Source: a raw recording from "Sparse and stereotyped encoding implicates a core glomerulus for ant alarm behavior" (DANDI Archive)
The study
The authors image odour-evoked calcium signals in the antennal lobe, the brain's first smell centre, of living clonal raider ants (Ooceraea biroi), using alarm pheromones, general odorants and a paraffin oil control. They ask how alarm pheromones are represented across glomeruli and how alike this is between individuals.

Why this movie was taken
It is one of many odour trials. A 91-day-old adult worker (ie1-DsRed, ObirOrco-QF2, 15xQUAS-GCaMP6s) receives the alarm pheromone 4-methyl-3-hexanol (48%) from 2.3 to 7.3 s. GCaMP6s in olfactory sensory neuron axons brightens as calcium rises. Both antennal lobes are in view, one above the other; right is anterior. Left panel: fluorescence. Right panel: largest rise among the planes over the first two volumes, black 0% or less, white +256%; falls are not shown. Two-photon, 40 volumes at 0.83 per second (about 1.2 s per frame), 0 to 47.18 s; 0.77 µm per pixel. Each frame is a maximum projection of 8 of 33 planes, 35-140 µm deep, so depth is lost. Sideways shifts were corrected; depth drift and bleaching were not. Movement can cause speckle, patches or bright edges at right. Dim planes were brightened at left.

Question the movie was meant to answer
Does calcium in the antennal lobes change around the odour pulse, and if so where, when and how similarly in the two lobes?

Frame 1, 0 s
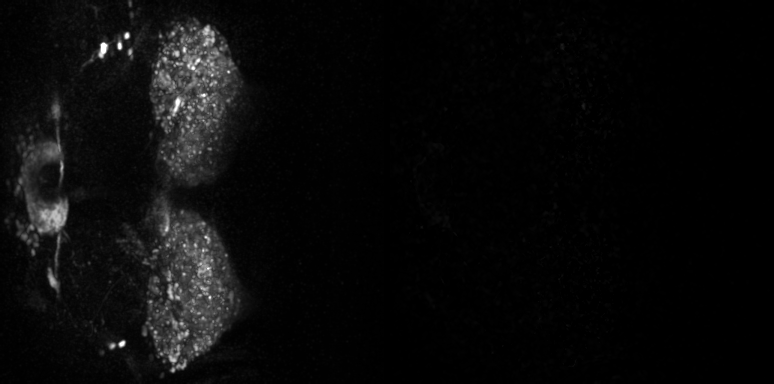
The two antennal lobes of this ant are at rest before the odour, with GCaMP6s giving the calcium baseline in their sensory axons. Olfactory sensory neurons in each antenna carry an odorant receptor paired with the co-receptor Orco. In insects generally, neurons sharing a receptor converge on the same glomerulus, where they excite projection neurons and local interneurons; clonal raider ants have about 500 glomeruli per lobe. When an odorant opens the receptor channels, spikes reach the axon terminals and calcium enters there, so the reporter reads the input to the lobe rather than its processed output.

The trial asks whether an alarm pheromone recruits many glomeruli or a few, and whether the lobes match. Both lobes, flanking the midline, show dense, grainy resting fluorescence, as expected of packed axon terminals; the brightest grains probably reflect uneven reporter levels or resting calcium, and need not be active glomeruli. Labelled structures behind them, including a ring-like one at the midline, lie outside the lobes, and their identity is uncertain.

The change map is nearly black, with only faint, scattered speckle. This volume helps define the baseline, so that is partly built in, but no glomerulus stands out in either lobe.

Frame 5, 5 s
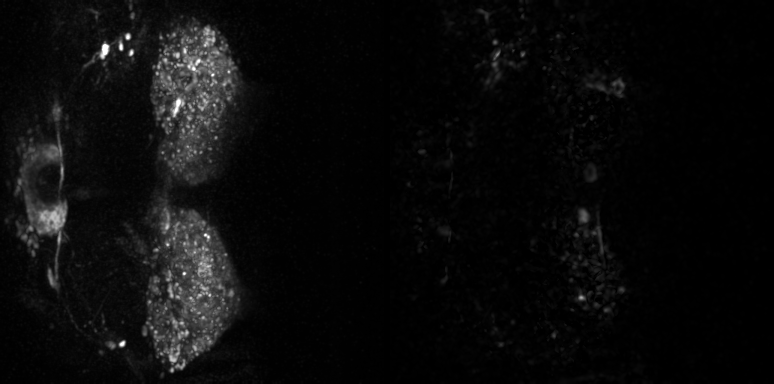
Olfactory sensory axons now give the first signs of a localised calcium rise, about 2.5 s into the pulse. A compact spot about the size of a glomerulus appears near the medial end of each lobe, at roughly mirror positions across the midline, and fluorescence has risen about 55% in one and 20% in the other. Neither stood out at 4 s. The lobe with the weaker medial spot also shows a patch at its anterolateral edge, up by nearly 40%, whose outer end is already a small ring, so a second group of terminals is probably filling with calcium at the same time. The pheromone has probably reached antennal neurons carrying responsive receptors, and their spikes are opening calcium channels in the terminals of matching glomeruli. The other lobe has no clear partner for this ring yet, so the match is partial.

Tissue movement is the main alternative. Speckle spread through both lobes around 2 s, too early and diffuse to be a convincing odour response, and the streak along one lobe's front edge, already faint at 1 s, and the patches behind the other look like displacement. Most of both lobes remain near baseline, favouring sparse recruitment if these sites persist.

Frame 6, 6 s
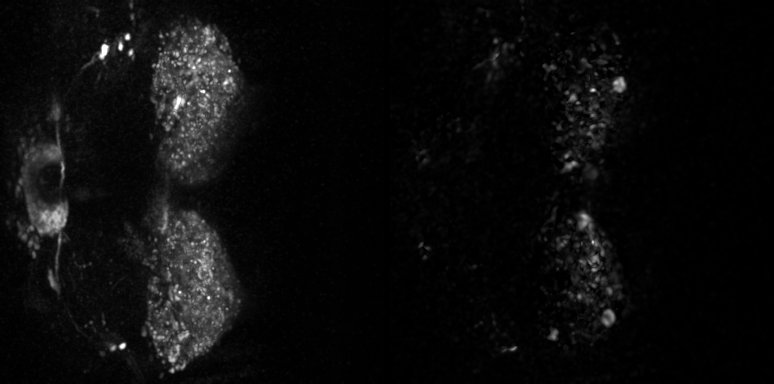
Calcium is rising in the sensory terminals of two roughly mirror-placed pairs of sites, so a few corresponding glomeruli in both lobes are probably responding. At the anterolateral edge of one lobe, the ring-ended patch has become a compact, brighter spot, up by nearly 100%, and the other lobe now has a matching spot near its own anterolateral edge, up by about 65%. The medial pair persists and is still rising, most clearly in the brighter lobe, where it has gone from about 55% to 90%; its partner remains much weaker. Continued odour probably keeps these neurons firing, while GCaMP6s, a slow reporter, sums calcium over successive spikes. The brighter medial lobe also gains an isolated spot near its posterolateral edge, with no clear partner.

Fine speckle has also spread through both lobes, just as the resting grain pattern changes, while the mean resting fluorescence of each lobe hardly alters. That favours a depth shift over broad recruitment, although weak activation of many glomeruli remains possible. An irregular medial patch in one lobe has no clear partner and could also be displacement. Persistence will be the test for the weaker sites.

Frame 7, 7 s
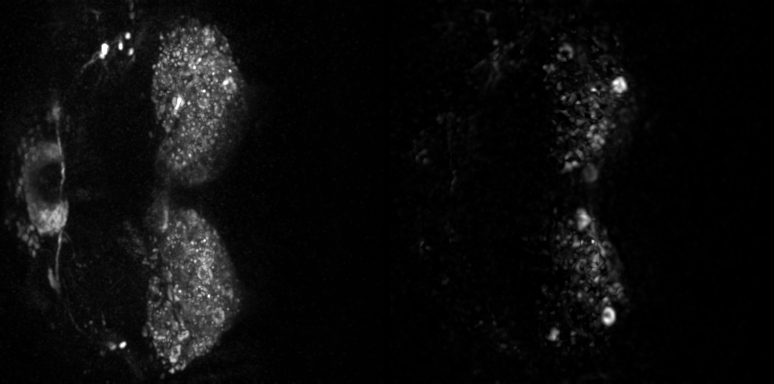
The anterolateral pair is firmly established: calcium is still climbing in the sensory terminals of what are probably corresponding glomeruli, as the pulse nears its end. Both sites stay in place and brighten to roughly 130–150% above rest, and they now stand out in the raw fluorescence, which displacement would not easily produce in mirror positions. In fluorescence each looks like a ring around a darker core, clearest on the change map in one lobe. In honeybees, labelled sensory axons end mainly in the outer part of a glomerulus [PMC4148592], so this may be activated terminals around a core with little sensory input.

The medial pair is also still rising, to about 115% in one lobe and 40% in the other, so neither pair has clearly reached a plateau and the two pairs seem to respond over a similar time. The posterolateral spot in one lobe persists. A ring at the posterolateral edge of the other lobe is now obvious, but it was faintly present at 1 s, before the odour, and it strengthens together with the speckle, so it is more likely exposed by displacement than evoked by odour. Speckle remains widespread and the resting grains have shifted again, so the clustered patches nearer the midline stay provisional.

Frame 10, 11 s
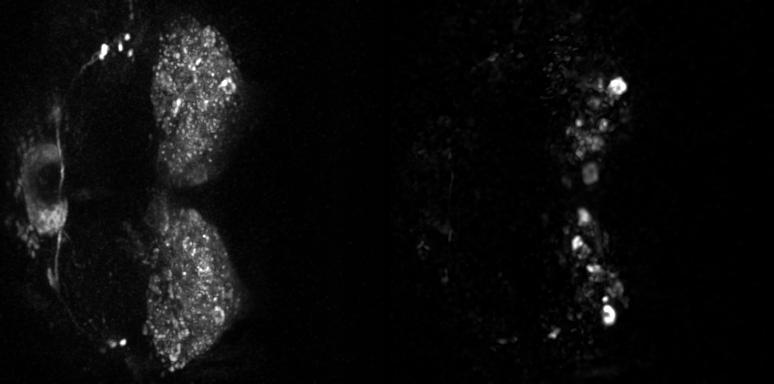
Calcium in the sensory terminals keeps rising for a few seconds after the odour valve closes at 7.3 s. By 11 s one anterolateral site has climbed from about 150% to 215% above rest and its partner from about 130% to 170%, with a dark core still visible in one lobe; the medial pair has also risen, though it remains unequal. Rise after valve closure means that GCaMP6s decay cannot be the whole explanation: the neurons probably go on firing, perhaps because odour lingers in the delivery tube, around the antennae or in the sensilla, while the slow reporter continues to fill.

Between these pairs, each lobe now shows several compact spots as fine speckle thins, some close to glomerulus size and others smaller. The brightest, near the medial site of one lobe, stands out at 8 and 11 s but fades into speckle at 10 s, while resting grains shift. Depth movement probably masks these weaker responses intermittently, so their apparent onset is unreliable. A fainter ring on the anterior edge, just medial to the anterolateral site, reaches about 70% in one lobe, and a much dimmer ring of about 25% lies at the mirror position in the other around 10 s, making a possible third pair. Most of each lobe's posterior part stays dark, favouring selective recruitment. The isolated posterolateral spot in one lobe remains, without a partner.

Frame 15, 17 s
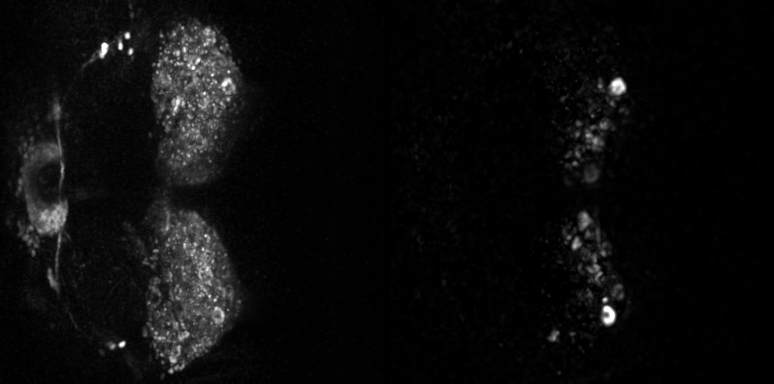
Calcium is now slowly falling in the medial pair of sites, while the anterolateral pair stays high almost 10 s after the valve closed. The medial site in the dimmer lobe, now a faint ring around a darker core, fades step by step, and its counterpart weakens too. The anterolateral pair remains near the top of the display scale, which could hide a small decline, though one site looks slightly dimmer by 17 s. GCaMP6s decay alone would probably have brought all sites down further, so some sensory neurons likely keep firing; receptors with higher affinity for lingering odour, or slower calcium clearance, could explain the different time courses.

The weaker spots between the pairs keep their positions from 11 to 16 s, strengthening the case that they are activated glomeruli. Their abrupt break-up into speckle at 17 s coincides with another change in resting grains, so it more likely reflects depth movement than sudden calcium clearance.

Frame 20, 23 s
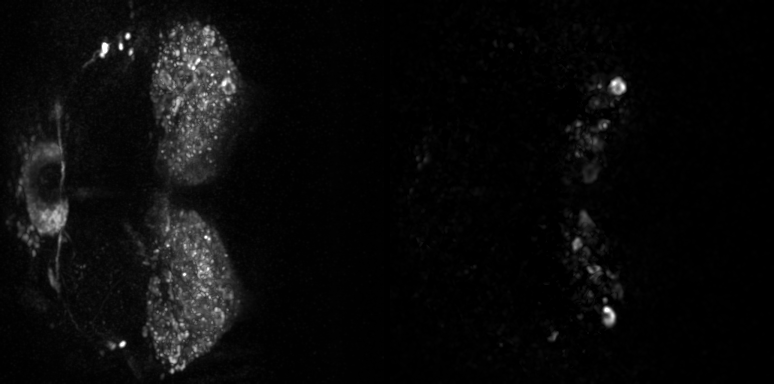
Calcium is now falling in nearly every responding set of terminals, including the anterolateral pair, which had stayed near the top of the scale until about 17 s. By 23 s the site in one lobe is dimmer, with a grey core appearing inside it, and its counterpart is less bright on the map and less distinct as a ring in raw fluorescence. The medial pair keeps fading gradually. Recovery over many seconds is slower than GCaMP6s decay alone would usually give, so sensory firing is probably tapering as odour clears from the antennae, although slow calcium extrusion could contribute.

The weaker spots between the pairs re-form in place at 18–19 s, break into speckle around 22 s as grains shift, then return dimmer at 23 s. This supports masking by depth movement, with a real decline underneath. The thin streak along one lobe's front edge is probably displacement. Bleaching could exaggerate the fall, but responding sites dim more than resting tissue.

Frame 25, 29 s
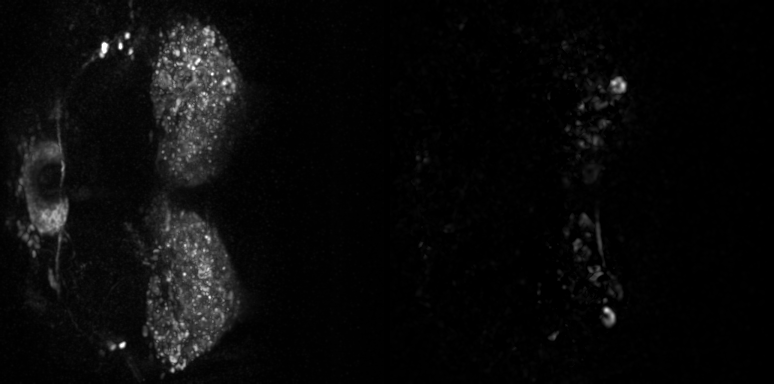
Calcium keeps draining slowly from the responding terminals, in a similar order in both lobes. The medial pair is closest to baseline: the site in one lobe is now a barely visible ring, and its partner has dimmed to a faint wedge, both at about a quarter of their peak. The anterolateral pair has also fallen, to a little under half its peak, but remains the strongest signal almost 22 s after the valve closed; one site is a ring with a clearer grey core, and the other has thinned to a crescent open on one side. That tail probably reflects tapering sensory firing, slow calcium clearance or both. The medial sites are not simply weaker: they fell to half of peak by about 21 s, whereas the anterolateral sites took until roughly 25–29 s. Their receptors may release the odour sooner or adapt faster, or their terminals may clear calcium faster.

The weaker spots between the pairs largely hold position through 28 s, then drop sharply at 29 s as the resting grains change. The long streak along one lobe's front edge appears in that same volume, so displacement probably explains it and part of the drop. No new site joins convincingly.

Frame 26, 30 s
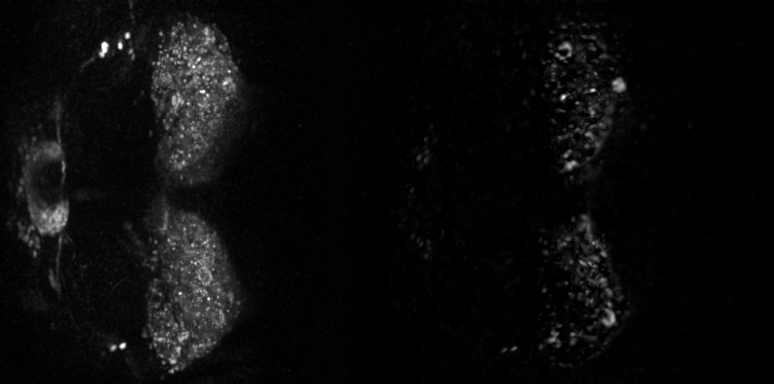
The brain has probably shifted in depth rather than the sensory neurons firing again. In a single volume about 23 s after the valve closed, fine speckle floods both lobes, the resting grains rearrange, and a rim appears along the anteromedial edge of one lobe. Paired dots also appear on labelled structures behind the other lobe. A second wave of odour input could raise calcium in many terminals, but would not readily explain edge signals and changes outside the lobes. Muscle or gut movement in the living ant is a possible cause.

The anterolateral pair survives the shift, so calcium there probably remains above baseline. One site loses its dark core, which cannot be read as physiology in this volume, while the other keeps the crescent shape it already had. The medial ring is barely detectable. The ring near the posterolateral edge of one lobe, seen earlier at 7 s, returns brighter than it was during the pulse and together with the speckle, so displacement explains it better than odour.

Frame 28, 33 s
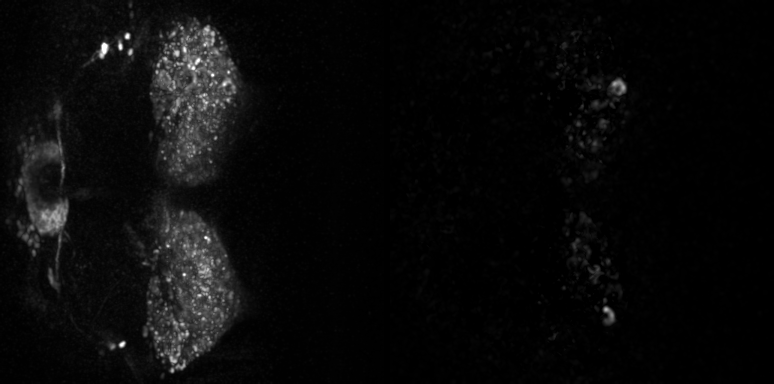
The tissue has returned close to the depth it held before the shift, showing that only a small set of sensory terminals still holds raised calcium about 25 s after the valve closed. The flood of speckle persists, slightly weaker, at 31 s, then collapses within one volume, together with the posterolateral ring, the anteromedial rim and the dots behind the lobe, as the resting grains rearrange again. The responding terminals in this movie take many seconds to recover, so such an abrupt, shared loss fits displacement better than a second burst of firing.

The anterolateral pair stays brightest: one site regains its ring and dark core, while the other remains a crescent. Because that crescent was present before the shift and outlasts it, it may partly reflect uneven calcium among terminals, although incomplete sampling in depth is equally possible. The weaker spots between the pairs return dimly, and the medial pair is barely above baseline, consistent with continued slow recovery in both lobes.

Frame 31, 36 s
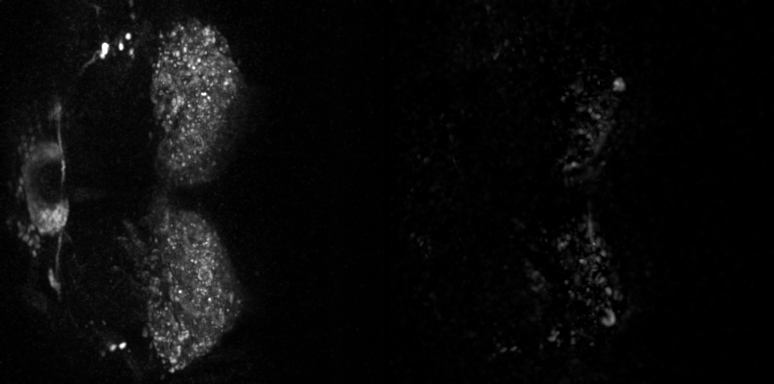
The brain has probably shifted in depth again, and stays displaced over the three volumes from 34 to 36 s, while the sensory terminals keep slowly losing calcium. At 34 s, fine speckle returns to both lobes as the resting grains rearrange, and a streak appears along the anteromedial edge of one lobe. By 35–36 s the other lobe gains a curved rim along its anteromedial side and a short band at its medial end, and patches appear behind the first lobe. Signals that trace tissue borders and extend outside the lobes fit movement better than late firing. The return to near the earlier depth at 33 s was therefore brief.

The anterolateral pair remains identifiable about 29 s after the valve closed. One site has dimmed by about a third since 33 s and has again lost its dark core; the other is nearly unchanged. Continued recovery probably contributes, although the unequal change suggests that the shift exaggerates the drop in the first. Speckle now hides the medial pair and the weaker spots, so their calcium cannot be judged here.

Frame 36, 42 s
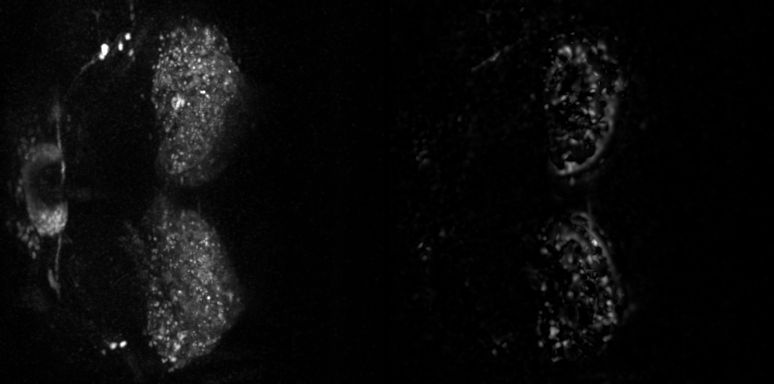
Brain displacement now dominates, and any remaining calcium signal in the sensory terminals is becoming hard to separate from it. Fine speckle grows in both lobes through 39 s, eases at 40 s, then returns and is strongest at 42 s, with rims tracing the anteromedial edges of both lobes. A thin labelled process behind one lobe also appears at 40 and 42 s. Late sensory firing would not readily produce these borders or a change outside the lobes. The posterolateral ring reappears at 38–39 s, again with speckle, further weakening it as an odour response.

As the speckle eases at 40 s, the anterolateral pair is recognisable, one site again a crescent, so some terminals probably still hold raised calcium nearly 33 s after the valve closed. By 42 s the pair can hardly be told from the speckle, which cannot be read as recovery. The displacement comes and goes from volume to volume, suggesting repeated movement of the living ant's tissue.

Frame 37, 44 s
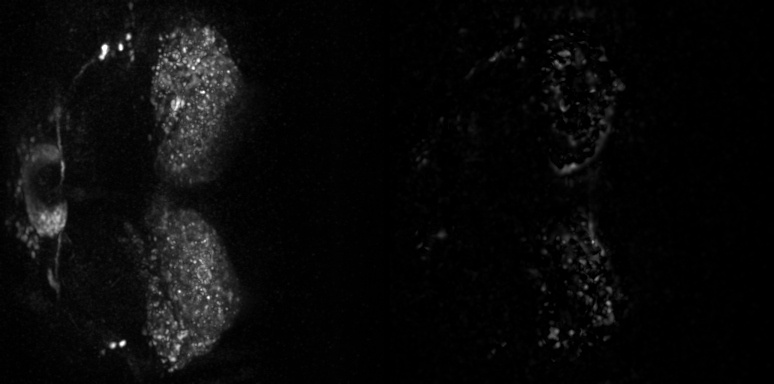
The antennal lobes have probably moved partway back toward their baseline depth, with no sign of fresh sensory firing. Within one volume the speckle weakens in both lobes and the resting grains rearrange. The rim fades along one lobe's anteromedial edge but persists, dimmer, along the other's, so the two sides may not be displaced equally. The labelled process behind one lobe now shows along more of its length, again pointing to movement beyond the lobes.

With less speckle, a small angular patch is visible near one lobe's anterolateral edge and a fainter spot near the other's, close to the earlier responding pair. Some terminals there may still hold a little calcium about 36 s after the valve closed, but neither site has a clear ring and both are about as bright as nearby speckle. Full recovery is therefore neither shown nor excluded. The medial pair cannot be judged.

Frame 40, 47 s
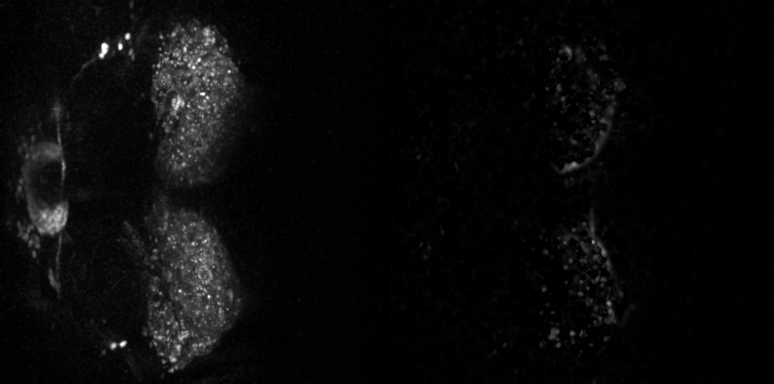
The sensory terminals end the trial near rest, with a little calcium probably left in the anterolateral pair. At 45–46 s both lobes come closer to their baseline depth: most speckle clears, and the rim nearly vanishes from one lobe while a streak stays on the other, again suggesting unequal displacement. In these calmer volumes a dim, compact patch remains near each lobe's anterolateral edge, almost 39 s after the valve closed. Both lobes have dimmed by about a sixth since the start, probably from bleaching or depth drift, and this would hide a small rise; relative to the rest of its lobe, one of these sites is still roughly 50% brighter than at rest. Residual calcium is therefore likely there and less certain in its partner, though neither patch has a ring and incomplete realignment could contribute. The medial pair is not distinguishable, consistent with near-complete recovery there. At 47 s speckle and both anteromedial rims return within one volume, which fits renewed movement, not firing.

Across the trial, calcium rose during the pulse in a few glomerulus-sized sites, most convincingly two roughly mirror pairs, kept rising for a few seconds after it, and decayed over tens of seconds. This supports selective, broadly bilateral input, though one odour alone cannot show how specific the pattern is.

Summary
In this ant, olfactory sensory neurons send axons from the antennae to the glomeruli of the antennal lobe. In insects generally, neurons sharing a receptor converge on the same glomerulus. GCaMP6s reports calcium in these terminals, so it reads input to the lobe rather than its output, although local inhibition can shape terminal activity in other insects such as flies [PMC4994068].

Both lobes began at rest, with grainy baseline fluorescence. Calcium first rose convincingly at about 5 s, during the pulse, in a medial pair of glomerulus-sized sites and, in one lobe, at an anterolateral site; the anterolateral partner in the other lobe was clear at 6 s. All four were still climbing at 7 s and kept rising after the valve closed, peaking around 10–12 s at roughly 180–220% in the anterolateral pair and 70–130% in the medial pair. Weaker sites between the pairs were distinct by about 11 s. The medial pair had fallen to half of its peak by about 21 s, the anterolateral pair only by about 25–29 s. Lingering odour, continued firing and slow calcium clearance could all contribute. Depth movement interfered throughout, flooding both lobes with speckle at 30 s and repeatedly after 34 s. By 45–46 s only a small residue was likely, mainly at one anterolateral site.

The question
Yes for the main sites: calcium rose around the pulse, most convincingly in the anterolateral pair, which at 7 s stands out in the map and in raw fluorescence and at 29 s remains in place. The medial pair also matches in position, appears in both lobes by 5 s and fades in a similar way, but is unequal in strength. A weaker pair of rings on the anterior edge, about 70% in one lobe and 25% in the other, may be a third match. The lobes therefore agree in the location and approximate timing of their main responses, with a weaker match among the smaller sites. A second trial of the same odour in this ant gives the same two pairs, the same inequality and many of the same weak spots. Paraffin oil alone, in this ant, gives no such mirror pairs: no glomerulus-sized rise exceeds about 30% in the first 20 s, against over 200% here, though that trial was imaged in a slightly different position and does show one small posterolateral spot. The unpaired posterolateral spot here is therefore doubtful as an odour response. Sparse recruitment agrees with related alarm pheromones in this species, which activated only a few of about 500 glomeruli [PMC11265976]. Speckle and rims at 36 and 47 s show why weak responses, complete recovery and exact glomerulus number cannot be settled, and one odour cannot show how specific the pattern is.

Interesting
1. Responding sites often form rings around darker cores (7 and 29 s). Sensory axons in honeybees end mainly in the outer part of a glomerulus [PMC4148592], and the same may hold here. Confidence is moderate: rings recur in the second trial, but depth shifts alter them. High-resolution stacks, with sensory axons and projection neurons labelled separately, would test this.

2. Terminal calcium goes on rising for about 3–5 s after the valve closes and stays raised for over 20 s. Persistent firing could prolong an alarm state, but lingering odour or slow clearance could give the same tail; in moths, much sustained pheromone firing was traced to odour sticking to the delivery tube [PMC11449909]. I am confident of the persistence, which recurs in the second trial and in another ant, and unsure of its cause. Measuring odour at the antenna while recording from sensilla, with shorter pulses and lower doses, would separate these.

3. The medial pair recovers faster than the anterolateral pair, in both lobes and in both trials, although the pairs begin to rise at about the same time. Receptors may differ in how long they hold the odour or in adaptation, or the terminals may differ in calcium clearance. Confidence is moderate, because the strongest site saturates the map and depth drift affects each site differently. Faster single-plane imaging across repeated trials and concentrations would test it.

